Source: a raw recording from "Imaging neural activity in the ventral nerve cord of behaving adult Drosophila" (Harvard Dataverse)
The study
The authors open the dorsal thorax of adult Drosophila to record nerve cord and neck connective activity by two-photon microscopy while the tethered fly moves its legs on a spherical treadmill.

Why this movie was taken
It is one whole trial of many, collected to assess the functional properties of the DNa01 descending neuron pair (split-GAL4 SS00731). Left: x-z cross-section of the neck connective; cyan is GCaMP6s (calcium), red is tdTomato (activity-independent), white is both. Cyan rising relative to red reports calcium; shared shifts or changes suggest tissue motion. Spots are not individually identified, may include other axons, and the fly's left/right is unrecorded. Horizontal scale 0.104 µm/px; vertical is depth, scale unknown, with spots optically elongated. Each frame averages 2 scans, smoothed, with no motion correction added. Right: infrared side view, one snapshot per frame, so steps and walking direction are not resolved; yellow is a computed tint marking pixels that moved during the frame. This panel is black where video is missing (video covers 1.5-235.5 s). 325 frames, 0.727 s apart, 0-235.5 s. Air puffs at 59.7, 125.8, 130.3, 148.3, 194.6, 220.3 and 226.2 s; behaviour is otherwise spontaneous. There is no control group.

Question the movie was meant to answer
Does calcium in these axons change over the trial, alike or differently between spots, and how do any changes relate in time to the fly's movements?

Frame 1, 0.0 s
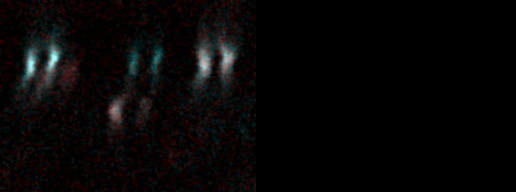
Descending neurons carry commands from the fly's brain to the motor circuits of its nerve cord, and this movie cuts across their axons in the neck connective. The targeted DNa01 neurons form a left-right pair, with dendrites in the brain and axons that run to the leg neuropils. Other work links them to steering during walking. When an axon fires, calcium enters through voltage-gated channels and GCaMP6s brightens, then fades over a second or more as calcium is cleared; tdTomato does not respond to calcium. The trial asks whether these axons become active together or separately, and whether they do so around leg movements or air puffs.

At the start, the two reporters are already unevenly balanced. GCaMP6s dominates in one lateral group and, more dimly, in the upper middle profiles, whereas the opposite lateral group carries both reporters and the deeper profiles lean toward tdTomato. This could mean different calcium levels, but unequal expression would look the same, so only change over time can decide. Most profiles appear doubled at similar spacing, so the tissue probably shifted between the two averaged scans, and the spots may overcount the axons. Video has not begun, so the fly's behaviour is unknown.

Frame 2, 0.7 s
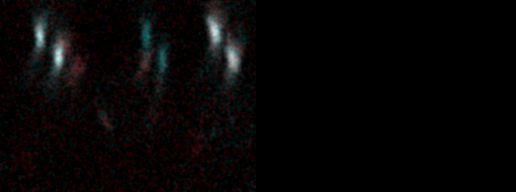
The neck connective is moving within the fly, and there is no clear calcium event yet. In the left lateral, upper middle and right lateral groups, the two members of each doublet have gone from side by side to a diagonal step, all by nearly the same amount and in the same direction. Separate axons would be unlikely to rearrange so identically, which strengthens the earlier reading that each doublet is one axon, or one tight cluster, caught at two positions by the paired scans.

The deeper profile has nearly vanished in both reporters, while a tdTomato-leaning patch has appeared under the middle axons. Loss of tdTomato as well as GCaMP6s points to tissue leaving or moving through the imaging plane rather than calcium clearance. The GCaMP6s-rich lateral axons look slightly more balanced with tdTomato, but one frame cannot separate a small calcium fall from motion. Leg, neck or gut contractions could be pulling the connective, but there is still no video to show which.

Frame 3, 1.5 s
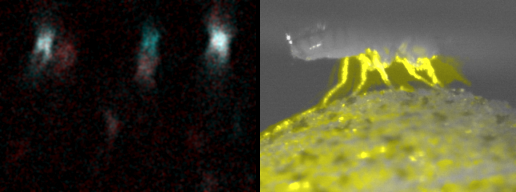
The fly is already moving its legs when the video begins, well before the first air puff, so this movement is spontaneous. Motion marks the visible legs and much of the ball's surface, so the legs are probably driving the ball in a bout of walking. The start of the bout is hidden, and no calcium change can yet be tied to it.

In the connective, each doublet has merged into a single profile in all three upper groups at once, strong support for one axon or tight cluster per doublet. The tissue probably shifted less between the two averaged scans. Leg movement could explain the earlier displacement, but the legs are moving now too, so the link is not simple.

The right lateral axon looks brighter and slightly richer in GCaMP6s, while the left does not brighten clearly. Overlap of the two scans would itself concentrate the signal, so a one-sided calcium rise remains only a possibility. The deeper profile has partly returned, which fits tissue moving through the imaging plane.

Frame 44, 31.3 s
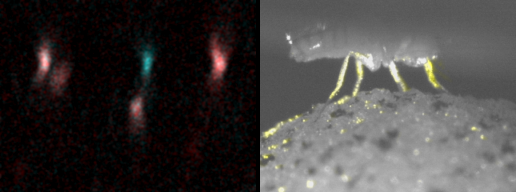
Both lateral axon groups now vary in calcium with the fly's movement; left and right are only labels here, since the fly's sides are unrecorded. When the legs drive the ball, at 1.5 s and again around 11, 21 and 26 s, GCaMP6s is strong in both. When the fly is nearly still, around 16-17 s and again from 29.8 s, both turn tdTomato-dominated, the right more so. At 6.5 s, when one leg, probably a foreleg, moves and the ball pauses for about one frame, the ratios dip only slightly, as expected if there is too little time for clearance.

Tissue motion alone would not explain this, because tdTomato stays bright while GCaMP6s falls, and the middle profile stays GCaMP6s-rich throughout. That steady bias probably reflects expression rather than firing.

The lateral axons are probably firing during walking-like bouts. Their signal starts to fall as the fly stops at 14.5 s, sinks by more than half within 3 s, and begins to rise again by 18.2 s, in the same frame that the ball starts moving. The fall therefore trails the stop as GCaMP6s decays, but whether firing leads movement at the start cannot be resolved at this frame rate. No puff has occurred, so this is spontaneous.

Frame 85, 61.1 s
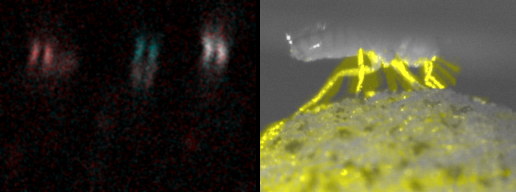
The two lateral axon groups, probably the DNa01 pair, can be recruited one side at a time as well as together. The legs restart at 34.9 s after a near-still spell; GCaMP6s rises on the left within a frame and is high by 36.3 s, while the right stays tdTomato-dominated and takes roughly 2 s longer to climb. Both sides are then high from about 41 s until the fly stops at 53.8 s, and both decay to low ratios over the next 4-5 s of standing. When the legs move again from 59.6 s, the order reverses: the right climbs at once and is elevated now, while the left stays flat. Shared tissue motion would not produce such opposite patterns. In other work, the right-left difference in DNa01 calcium follows body rotation [PMC12778575], so this would suit a steering signal, but turning direction cannot be read here.

The middle profile stays GCaMP6s-rich even at rest, supporting an expression bias. Doubling is clear in several moving frames but absent at rest, so movement probably displaces the connective.

The fly is still through 58.9 s and starts moving in the same frame as the first puff at 59.7 s, so the puff probably triggered this bout.

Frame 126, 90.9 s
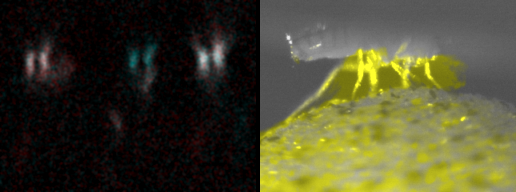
The lateral axon groups, probably the DNa01 pair, trade dominance during movement, then fall together in a full stop and come back right-first. The right-only activity of 61.1 s lasts to about 63 s, then wanes through a brief stall as the left climbs, so by 66.1 s GCaMP6s is strong on the left and the right leans toward tdTomato. Both are high from about 71 to 75.6 s. The fly then stands almost motionless from 76.3 to 79.2 s and both ratios drop by more than half, consistent with calcium clearing. When the legs restart at 80.0 s the right is high within a frame, and the left needs about another second and a half to follow. Both are high at 85.8 s, the left leads strongly near 88 s, and now the right leads again.

Calcium in the two groups therefore depends on walking-like movement, but which side is higher does not simply report whether the legs are active. A tdTomato-rich patch beside the left axon keeps its balance while the axon's ratio swings, and the middle profile stays GCaMP6s-rich, so shared motion is a poor explanation. No puff falls in this interval, so the stop, restart and switching probably reflect internally generated commands, perhaps for turning, which cannot be read here. The deep profile comes and goes in both reporters, fitting tissue motion.

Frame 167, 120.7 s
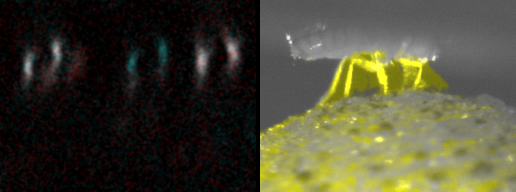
The lateral axon groups, probably the DNa01 pair, pass from shared and left-biased activity through a shared fall to a gradual recovery. Both are high at about 94 and 97 s as the legs drive the ball. The fly then almost halts near 99 s, and the right falls to a clear tdTomato bias while the left stays GCaMP6s-rich through 101 s, so one side can drop out while the other is sustained. Both are elevated again at 106.1 s.

From 106.9 s the ball and standing legs are still, but the forelegs keep moving in the air until about 109.8 s, perhaps rubbing or grooming. Both ratios fall steadily through this and are low by 110.5 s, with a decay of about 2 s, so foreleg movement alone does not appear to sustain these axons. No puff falls in this interval, so the pause and restart look spontaneous.

Walking-like movement resumes at 113.4 s. The left begins to climb within a frame and the right about 1.5 s behind it, and both build over several seconds of strong ball movement; now they are closer to balance, the left slightly more. Because the ball moves hard well before the ratios recover, movement and calcium level do not scale simply.

The middle profile and the patch beside the left axon keep their biases. Wide doubling now, but single profiles in earlier moving frames, suggests that movement displaces the connective only intermittently.

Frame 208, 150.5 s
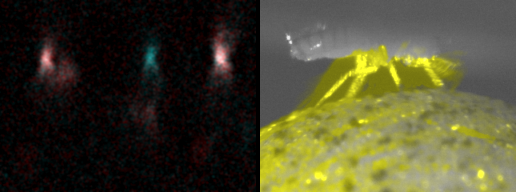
The lateral axon groups, probably the DNa01 pair, go through three stops in this interval and recover differently each time. After a short stop at 121.4-122.1 s the legs restart spontaneously, and GCaMP6s climbs on the left while the right keeps falling until 125.0 s. The strong left bias at 125.7 s was therefore built before the 125.8 s puff; the right then rises partway. The fly halts again at 128.7-129.4 s and is moving in the same frame as the 130.3 s puff, with the left still ahead. Both sides become high from about 135 to 142 s.

By 145.4 s the fly is almost still and both sides are tdTomato-dominated, consistent with calcium clearing. The 148.3 s puff finds the fly standing, and the legs start within that frame. By now, about 2 s into this vigorous bout, both ratios are recovering but remain below balance, the right slightly ahead. Vigorous movement therefore does not require high calcium in either group, although GCaMP6s may still be accumulating.

Two puffs have now been followed at once by movement from rest, so they probably trigger bouts, yet the side that leads differs. The middle profile keeps its GCaMP6s bias.

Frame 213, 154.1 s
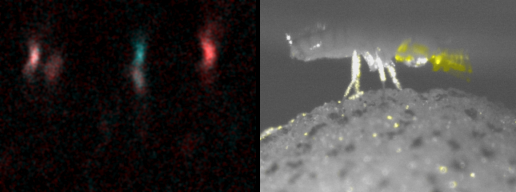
The lateral axon groups, probably the DNa01 pair, gain a little calcium late in the vigorous bout, then lose it as the fly stops driving the ball. At 151.2 s, with the legs still moving hard, GCaMP6s comes closer to balance with tdTomato on both sides. The low ratios at 150.5 s may therefore have been an early or delayed stage of a weak rise. By 151.9 s the ball has slowed, and over the next 2 s both axons turn tdTomato-dominated, the right more strongly. tdTomato stays bright there, which fits GCaMP6s decaying as calcium is cleared rather than the axon leaving the plane.

The fly is not fully still. Its standing legs hardly move, while the forelegs, probably, keep moving in the air ahead of the body, perhaps rubbing or grooming. Calcium keeps falling through this, so foreleg movement alone does not appear to engage these axons; they seem tied more to walking-like movement. The middle profile keeps its GCaMP6s bias.

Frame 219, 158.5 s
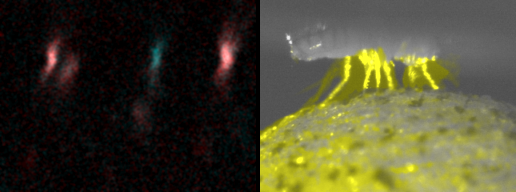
The fly passes from foreleg movement in the air to a new whole-body bout, and calcium in the lateral axon groups, probably the DNa01 pair, rises only after the legs have started, the left first. Through 155.5 s the standing legs and ball stay still while the forelegs keep moving, and both groups remain tdTomato-dominated, supporting the idea that foreleg movement alone does not engage them. The other legs begin moving by 156.3 s. The left gains part of its GCaMP6s signal by 157.0 s, one frame later, and then holds; the ball is driven hard by 157.7 s, yet the right stays low until 158.5 s, when it makes a similar partial gain.

The left's delay is short enough for GCaMP6s rise time, so firing there could have begun with the movement. A lag near 2 s on the right seems too long for that, so strong firing on the right probably did not start this bout; weak firing could go undetected. The second side may join once walking or turning is under way. The last puff was 8 s before the restart, so this looks spontaneous.

All upper profiles shift sideways together while the middle keeps its GCaMP6s bias, so the connective moves, but motion alone would not explain the side-by-side difference in timing.

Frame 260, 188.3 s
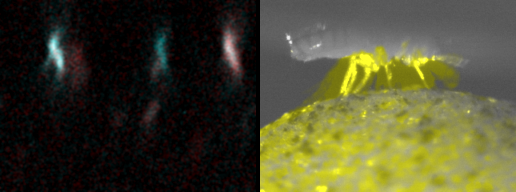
The lateral axon groups, probably the DNa01 pair, alternate between one-sided and shared activity across two stops, and end with the left far ahead. As the ball is driven hard, the left surges to GCaMP6s dominance by 160.7 s while the right stays tdTomato-dominated; the right catches up by 163.5 s, when both are near balance. The fly stands still from 165.0 to 166.5 s and both fall. In the next bout the right is briefly ahead near 169.4 s, the left near 171.6 s, and the right again at 173.0 s. A second stop near 175 s lowers both again, and they recover only partway by 183.2 s, although the legs keep moving. From about 185 s the left jumps to strong GCaMP6s dominance within two frames while the right stays low; at 188.3 s the left is still high and the right has begun to rise.

No puff falls in this interval, so these swings are probably spontaneous commands. The repeated left-sided surges could bias steering; turning is unreadable. Sustained ball movement with low ratios near 180 s shows again that movement and calcium scale only loosely.

All three upper profiles form the same V at 173.0 s, so the connective moved, while the middle profile and the patch beside the left axon keep their biases.

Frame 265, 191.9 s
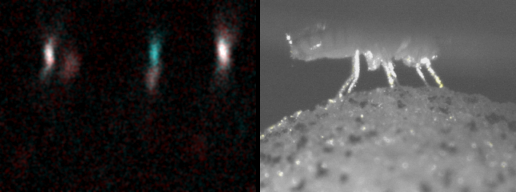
The lateral axon groups, probably the DNa01 pair, lose their left-right imbalance before the fly stops, and their calcium then begins to decay. While the legs still drive the ball, the left slips from GCaMP6s dominance at 188.3 s toward balance by 190.4 s, as the right climbs from a tdTomato bias to near balance. These opposite changes again argue against shared motion, and the left-sided drive was evidently brief.

By 191.2 s the ball has almost stopped and only a foreleg still sweeps, yet the right remains near its highest ratio of the interval. Both sides tilt toward tdTomato at 191.9 s, with the fly standing still. Calcium thus outlasts movement by about a frame, as expected if firing drops near the stop and GCaMP6s fades more slowly; lingering signal here need not mean continued firing.

No puff falls in this interval, so the stop looks spontaneous. Clear doubling at 189.7 s, during the bout, disappears at rest, while the middle profile keeps its GCaMP6s bias.

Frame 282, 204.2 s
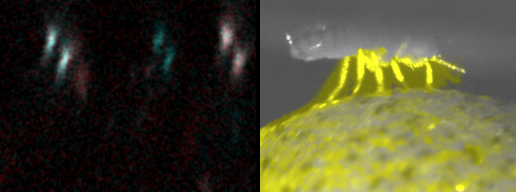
The lateral axon groups, probably the DNa01 pair, finish clearing calcium at rest, then come back unequally, with the left leading. Both are strongly tdTomato-dominated by 194.1 s with the fly almost still, so the near-balance at 191.9 s was lost within 2.2 s, a decay of about 2 s.

The 194.6 s puff finds the fly standing; a leg stirs at once and the ball turns by 195.6 s, so the puff probably triggered this bout. At 196.2 s the legs are moving but both ratios have only partly recovered. As the ball is driven harder, GCaMP6s reaches balance on the left at 197.7 s and dominates there by 198.5 s, while the right still leans toward tdTomato. Calcium again builds after movement is under way.

During a pause at 199.9-200.6 s both decline, the left from near balance, probably residual calcium. The legs restart at 201.4 s, and by 202.1 s the left has risen again while the right remains at its lowest, so movement resumes with one-sided drive. Now, with hard ball driving, the right recovers toward balance. Shared doubling shows the connective moving, but cannot explain opposite ratio changes.

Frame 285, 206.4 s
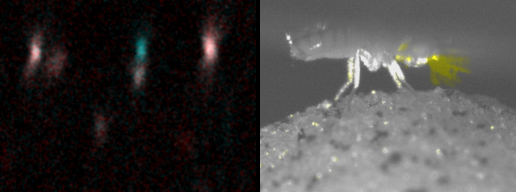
The lateral axon groups, probably the DNa01 pair, lose calcium as the fly stops driving the ball, the left starting before the right. The left falls from clear GCaMP6s bias at 204.2 s to near balance by 205.0 s, while the legs still move and the ball slows. The right instead stays near balance through 205.7 s, when the ball has almost stopped, then tilts mildly toward tdTomato with the left by 206.4 s. The left-first order resembles the stop near 191 s, but two stops cannot show whether right-sided drive helps end walking or its signal simply outlasts it.

The fly now stands while one or both forelegs sweep in the air, perhaps beginning to groom. Calcium falls through this, as near 108 and 154 s, again suggesting that these axons follow walking-like rather than foreleg movement, although residual signal could hide a small response. No puff falls here, so the switch looks spontaneous.

The doublets merge as the fly stops, and the middle profile keeps its GCaMP6s bias, so displacement alone would not explain the lateral ratio fall.

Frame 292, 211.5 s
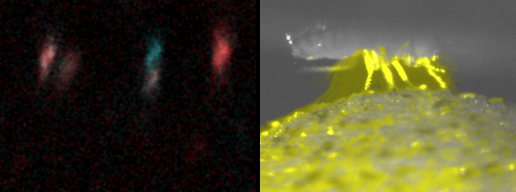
The lateral axon groups, probably the DNa01 pair, finish clearing calcium while the fly stands, and only the left begins to recover when the legs restart. From a mild tilt toward tdTomato at 206.4 s, both ratios fall by more than half by 209.3 s, through foreleg sweeping that ends with the leg almost still, again giving no sign that foreleg movement engages these axons.

By 210.1 s the legs drive the ball, yet both groups remain tdTomato-dominated. GCaMP6s gains modestly on the left at 210.8 s, one frame later, while the right stays low through 211.5 s. The left led near 156-158 s too, but the right led at 80.0 s, so the first side to respond is not fixed. The leading side's short delay is compatible with GCaMP6s rise time; the longer silence on the other side suggests that one-sided drive is added according to the turn, which cannot be read. The last puff was 15 s before, so the restart looks spontaneous.

All upper profiles double together at the restart and then shift sideways, so the connective moves with the bout.

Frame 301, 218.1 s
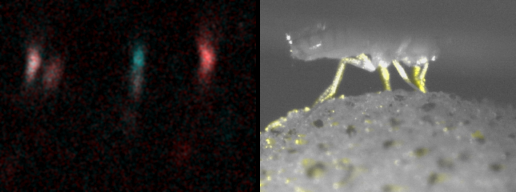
The lateral axon groups, probably the DNa01 pair, gain calcium as the bout continues, but in alternation rather than together. The left climbs to just below balance by 213.0 s while the right stays low. The right then recovers partway at 213.7-214.5 s, more than 3 s after the legs restarted, as the left dips. The pattern reverses again: the left recovers by 215.1 s and reaches a slight GCaMP6s bias by 216.6 s, while the right slips back by 215.9 s with the legs still moving. The left's advantage grows as ball movement weakens, so this signal does not simply report vigour; alternating one-sided drive, perhaps for turning, is more likely.

By 218.1 s the fly is almost still and both ratios have fallen, the left only mildly, probably because calcium has just begun to clear. The right had declined before the stop, which weakens the idea that late right-sided activity helps end walking. No puff falls here, so the stop looks spontaneous. The middle profile and the patch beside the left axon keep their biases despite shared displacement.

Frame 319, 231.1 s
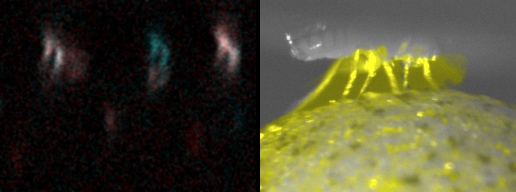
The lateral axon groups, probably the DNa01 pair, finish clearing calcium at rest, then come back with the right leading before the balance reverses. By 220.2 s both are strongly tdTomato-dominated in the nearly still fly. The 220.3 s puff is followed by hard ball driving from 221.0 s, so it probably triggered this bout. The right begins to gain GCaMP6s with the movement, nears balance by 222.4 s and peaks slightly above it at 223.9 s, while the left stays at its resting level for about 3 s of walking.

The left recovers partway from 224.6 s as the right falls back, and the two are even at 226.8 s as the ball briefly stalls. The left then slips back by 229.0 s while the right stays higher, so the 226.2 s puff, given during ongoing activity, brings no obvious shared rise. After another stall near 229.7 s, and now with hard ball driving, the left nears balance and the right tilts mildly toward tdTomato.

Right-first recovery here, against left-first near 211 s, suggests that neither side has a fixed role in starting movement; steering remains a plausible but unreadable cause. The connective shifts and doubles, yet the middle profile keeps its GCaMP6s bias.

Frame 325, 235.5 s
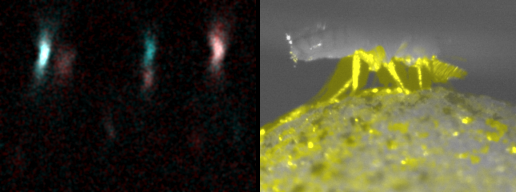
The lateral axon groups, probably the DNa01 pair, end the trial by trading dominance again while the fly keeps moving its legs. The right climbs from a mild tdTomato bias at 231.1 s to balance at 232.6 s and a slight GCaMP6s bias at 233.3 s, with the left near balance. The order then reverses: by 234.0 s GCaMP6s gains on the left while the right starts to slip, and by 235.5 s the left is strongly GCaMP6s-dominated and the right tdTomato-leaning. The handover takes about 2 s, and ball movement dips briefly at 234.0 s without both sides falling.

No puff falls here, so the switch looks spontaneous. Opposite ratio changes, with the middle profile and the patch beside the left axon keeping their biases, argue against shared motion.

Across the trial, both sides lose calcium when walking-like movement stops, yet during movement they vary partly independently. That fits paired steering commands, but turning is unreadable here, and timing alone cannot show that these axons drive movement.

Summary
Descending axons carry brain commands through the neck to the leg circuits. GCaMP6s reports their calcium, which trails firing, and tdTomato provides an activity-independent reference. Two lateral axon groups, probably the DNa01 pair, change repeatedly during the trial. Both tend to be elevated while the legs drive the ball, as near 11-26, 41-53 and 135-142 s; the typical GCaMP6s/tdTomato ratio is roughly 2.5-3 times its resting value. Both become tdTomato-dominated when the fly stops, as after 14.5, 29.1, 53.8, 76.3, 106.9, 145.4, 191.2 and 205.7 s, falling with a time constant of about 2 s while tdTomato stays steady.

During movement, the groups also act separately. The right is high alone at 61.1 and 222-224 s, the left at 125.7, 160.7 and 186 s, and dominance passes from right to left between about 233 and 235.5 s. The connective shifts during many bouts, but a middle profile keeps its GCaMP6s bias throughout, so motion alone does not explain the lateral changes.

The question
The movie answers partly. Calcium clearly changes, and differently between spots: the lateral groups fluctuate, while the middle profile and the patch beside the left axon keep their biases. The lateral groups fall together at rest but vary partly independently during movement. Higher calcium accompanies walking-like movement, yet within sustained bouts the amount of ball movement predicts it only weakly, and movement can occur with both low (150.5, 210.1 s). At most clear restarts one side starts to rise within about a frame and the other may follow seconds later. All five puffs that reach a standing fly (59.7, 130.3, 148.3, 194.6, 220.3 s) are followed by walking-like movement within about 1 s, although rests also end spontaneously and often quickly. The calcium that follows has no fixed side: the right leads after 59.7 and 220.3 s and slightly after 148.3 s, the left after 130.3 and 194.6 s. Turning, axon identity and causation remain unresolved, and this is one trial without a control.

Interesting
1. After a restart the two sides often join at different times. The second side can trail the legs by roughly 2-4 s (right at 156.3-158.5 and 210.1-213.7 s, left at 59.6-63 and 221.0-224.6 s), whereas the first usually rises within about a frame, which GCaMP6s kinetics could explain. Firing on the first side could therefore begin with or before movement, while the second is probably added once walking is under way. Confidence is good for the staggered rises and low for what starts walking, since weak firing could go undetected. Electrophysiology at bout onset, and timed silencing, could test this.

2. Foreleg movement in the air, with the ball still, accompanies low or falling calcium (106.9-109.8, 152.7-155.5, 206.4-209.3 s). The signal decays at a similar rate in rests without it. The drive may be specific to walking-like movement. Confidence is moderate, because each episode follows a stop and decaying signal could hide small responses. Imaging through many scored grooming and walking bouts would test it.

3. The two sides sometimes change in opposite directions, near 124, 188-190, 213-216 and 233-235.5 s. In other work, the right-left difference in DNa01 calcium follows body rotation [PMC12778575], and inputs to its partner DNa02 are arranged to excite one side while inhibiting the other [PMC12279373]. A similar see-saw input could act here, or the axons could simply follow alternating turns. Confidence is good for the opposite changes but low for the mechanism. Imaging both identified axons with ball rotation, then silencing one side, could separate these.

